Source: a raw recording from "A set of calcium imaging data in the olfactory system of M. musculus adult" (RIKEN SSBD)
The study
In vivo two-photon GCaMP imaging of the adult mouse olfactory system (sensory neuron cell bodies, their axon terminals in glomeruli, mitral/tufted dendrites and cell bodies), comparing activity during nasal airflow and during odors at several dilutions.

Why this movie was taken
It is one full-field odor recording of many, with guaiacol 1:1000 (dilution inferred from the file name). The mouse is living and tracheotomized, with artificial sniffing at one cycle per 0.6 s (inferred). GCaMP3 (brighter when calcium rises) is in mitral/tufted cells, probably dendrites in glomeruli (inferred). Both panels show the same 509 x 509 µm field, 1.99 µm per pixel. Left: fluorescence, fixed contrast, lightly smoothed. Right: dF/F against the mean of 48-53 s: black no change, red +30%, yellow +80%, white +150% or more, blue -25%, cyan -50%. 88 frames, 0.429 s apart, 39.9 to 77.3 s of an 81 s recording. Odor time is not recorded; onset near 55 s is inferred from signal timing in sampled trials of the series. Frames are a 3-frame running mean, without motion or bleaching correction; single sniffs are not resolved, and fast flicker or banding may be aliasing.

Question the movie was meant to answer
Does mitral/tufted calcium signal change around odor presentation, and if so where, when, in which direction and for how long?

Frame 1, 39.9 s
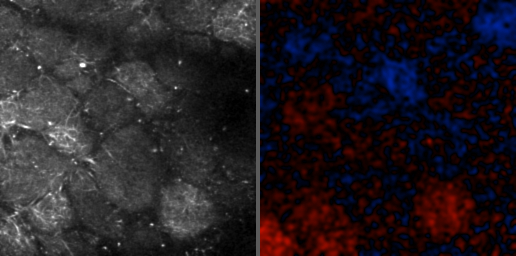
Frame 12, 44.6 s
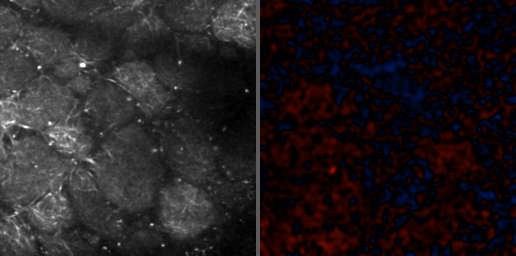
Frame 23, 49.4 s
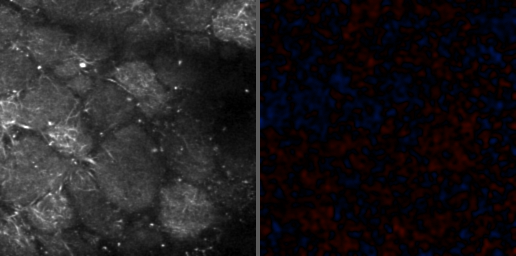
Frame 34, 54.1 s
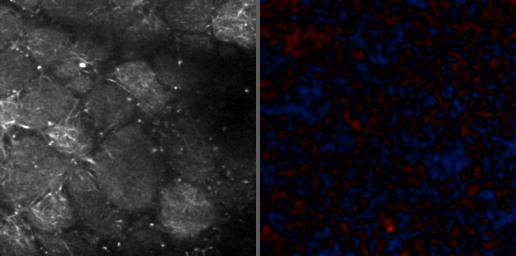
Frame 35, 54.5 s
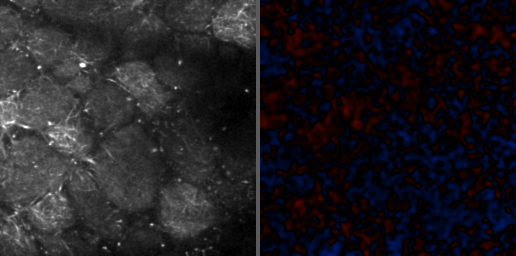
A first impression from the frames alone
Clean-air sniff coupling seems to predict the odor response: coupled glomeruli give suppressed, transient or weak responses, quiet ones give sustained excitation. Seen: in 39.9-54.5 s the two upper glomeruli, the rounded, the compact and the bright round ones fluctuate as whole units, while the largest and left-edge ones barely do. After odor, the coupled upper pair falls below baseline, the rounded and compact ones collapse within about 5 s, and the bright round one reaches only 20-30%. The quiet left-edge, small round and largest glomeruli stay raised until about 67 s, and the left-edge and small round ones are among the strongest. The notes record both properties but never join them. Inference: airflow-driven glomeruli may have tonic receptor drive that guaiacol occludes, adapts or antagonizes, whereas quiet ones have headroom. A lower-left corner glomerulus that is raised at 39.9 s and later excited is a possible exception, so this is a tendency in few units.

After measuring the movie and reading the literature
Sniff-driven glomeruli tend to quiet during odor
In one patch of a mouse's olfactory bulb, the few spots that fell silent during a smell were all spots that had been pulsing with each sniff of clean air, but many other pulsing spots were excited instead, and the link was not significant in one of three repeats.

The tests that would settle the idea, airflow off, other odors and fields, and sensory-axon imaging, could not be run. Three of the robustness checks that could be run came out against it: the link is not significant in one of three trials, nor without the suppressed glomeruli, nor among the glomeruli the first reader did not name.

What is seen is a real sniff-related rhythm. Before odor, some glomeruli fluctuate as whole units at 0.66 Hz, the frequency to which a 0.6 s sniff should alias. Averaging hides over 80% of it. The map of coupled and quiet glomeruli repeats in both other trials of the same field, and an artificial rhythm added to quiet glomeruli is recovered, so quietness is not a detection failure.

Coupling correlates negatively with fluorescence at 62-67 s over 23 glomeruli: -0.61 and -0.57 in Guaiacol_3 and 2, -0.23 in Guaiacol_1; brightness does not explain this. In counts, every glomerulus below -10% was in the coupled half (4 of 4, 3 of 3 and 2 of 2), but these are only 4 different glomeruli and p is 0.037 at best. Among 11 coupled glomeruli 5 to 8 remain excited above +10%, and 3 to 4 of 12 quiet ones respond below +10%. Coupling does not foretell the response of a given glomerulus.

The simplest account is a floor: only a glomerulus with ongoing activity can be seen to lose it. Two of the 4 suppressed glomeruli show this well. The oblique one rests at 55 to 70 but falls to 36-38 in every trial, losing its rhythm; the bottom one, uncoupled in Guaiacol_1, was not suppressed then, yet was coupled and suppressed in the next two, ending at the same level. The other 2, the upper-right corner and left dark ones, contradict a fixed floor and keep part of their rhythm. The oblique one may also have changed focus slightly. Whether inhibition, receptor effects or adaptation removes the drive is untested, as is the reader's occlusion idea.

Processing is unlikely to have created the rhythm, since averaging affects all glomeruli alike, but division by resting brightness strengthens the correlation: in fully absolute units it is not significant.

The nearest paper opened, PMC6597857, already states that odor suppression is only apparent when ongoing activity is high; PMC7378796 links clean-air sniff-locking to cell classes with different odor responses. What remains new is one small glomerulus-level example. The probable source, Iwata et al. 2017, could not be read.

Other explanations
1. The proposed rule (airflow-driven glomeruli are occluded, adapted or antagonized, quiet ones have headroom), about 15%. For: rho -0.57 to -0.61 in 2 of 3 trials, surviving F0 control; still negative, though n.s., without suppressed units in those 2 trials (-0.37, -0.38). Against: n.s. in Guaiacol_1, 5-8 of 11 coupled glomeruli stay excited, early excitation not significantly lower.
2. Chance or selection, about 20%. For: 23 glomeruli, one field, one odor; unnamed units n.s.; bootstrap intervals G1 -0.57 to 0.30, G2 -0.81 to -0.21, G3 -0.81 to -0.15, neighbours treated as independent.
3. Recent odor history, about 10%. Guaiacol_1 differs from 2 and 3 in F0 and coupling of the oblique, bottom and rounded units. Order and interval of trials are not recorded, so untested.
4. Brightness, depth or focus. Coupling follows F0 (0.65-0.70), but F0 does not predict late dF/F (-0.07 to -0.25) and controlling for it changes little. Pre-odor pixel structure repeats at r 0.93-0.99 in six of seven checked units, but only 0.84-0.95 in the oblique one, so a small focus change there is not excluded. Depth cannot be measured.
5. Motion, bleaching or splice: drift at most 0.2 px, background 4.4-5.1 counts throughout, no repeated frames. Unlikely.

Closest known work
Nearest, PMC6597857 (opened, passages): artificial inhalation and GCaMP6f in mouse mitral/tufted cells; the fluorescence decrease is 'only apparent when ongoing activity (reflected in preodor fluorescence) is sufficiently high'. Same: visible suppression needs ongoing activity. Differs: single cells at 0.25 Hz, no comparison of clean-air rhythm across glomeruli. Left as new: only a glomerulus-level example of that rule, in 4 suppressed glomeruli of one field. It cites Kollo 2014, Economo 2016 and Diaz-Quesada 2018 (not read).
PMC7378796 (opened, passages): clean-air sniff-locking classifies mitral versus tufted cells, whose putative classes differ in odor responses. Same: baseline sniff coupling informs odor response. Differs: waveform/phase and cell type, not glomerular amplitude.
PMC11908152 (opened, passages): excited, suppressed and non-monotonic M/T glomeruli in one field, attributed to inhibition. Differs: no sniff-coupling predictor in the passages read.
PMC7335155 (opened, passages): mixture antagonism in sensory neurons; inhibitory responses more easily detected in glomeruli. Cites Inagaki et al. 2020 (not read).
PMC3610170 (opened, passages): sniff timing predicts M/T time courses; no link between pre-odor coupling and response sign found.

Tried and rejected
In the order Guaiacol_3, 2, 1: total pre-odor SD as predictor -0.43, -0.55, -0.02; slow (<0.35 Hz) fluctuation 0.00, 0.00, 0.16; late/early ratio -0.33, -0.40, -0.12, all n.s.; outline-free tiles -0.31, -0.21, -0.05 (F0-partial -0.45, -0.38, -0.26). The cleaner sinusoid fit gives -0.55, -0.59, -0.16; excited-only -0.24, -0.26, +0.12, n.s.. Cross-trial prediction: coupling in G1 against late response in G3 -0.22 and in G2 -0.24, both n.s.; coupling in G3 against late response in G1 -0.51, p 0.014. Change G1 to G3 in coupling against change in late dF/F -0.52, but change in F0 gives -0.49 and F0 is shared by the ratio, so not counted. Rhythm change during odor against late response 0.52-0.77: near-tautological, since excited glomeruli follow the odor sniffs. A general fixed floor, my first reading, held in only 2 of 4 suppressed glomeruli and was narrowed. One script failed on syntax.
Could processing create it? The running mean scales every glomerulus equally at the sniff frequency, so it hides amplitude but cannot rank glomeruli. dF/F magnifies low-F0 units and both axes divide by F0; in absolute units (dF late against coupling % -0.51, -0.43, -0.12; absolute coupling against absolute dF -0.32, -0.25, -0.00, n.s.) the link weakens. Single-plane imaging may mix neuropil and depth. The 8-bit display and excerpt do not explain the suppressed levels, which lie well above black.

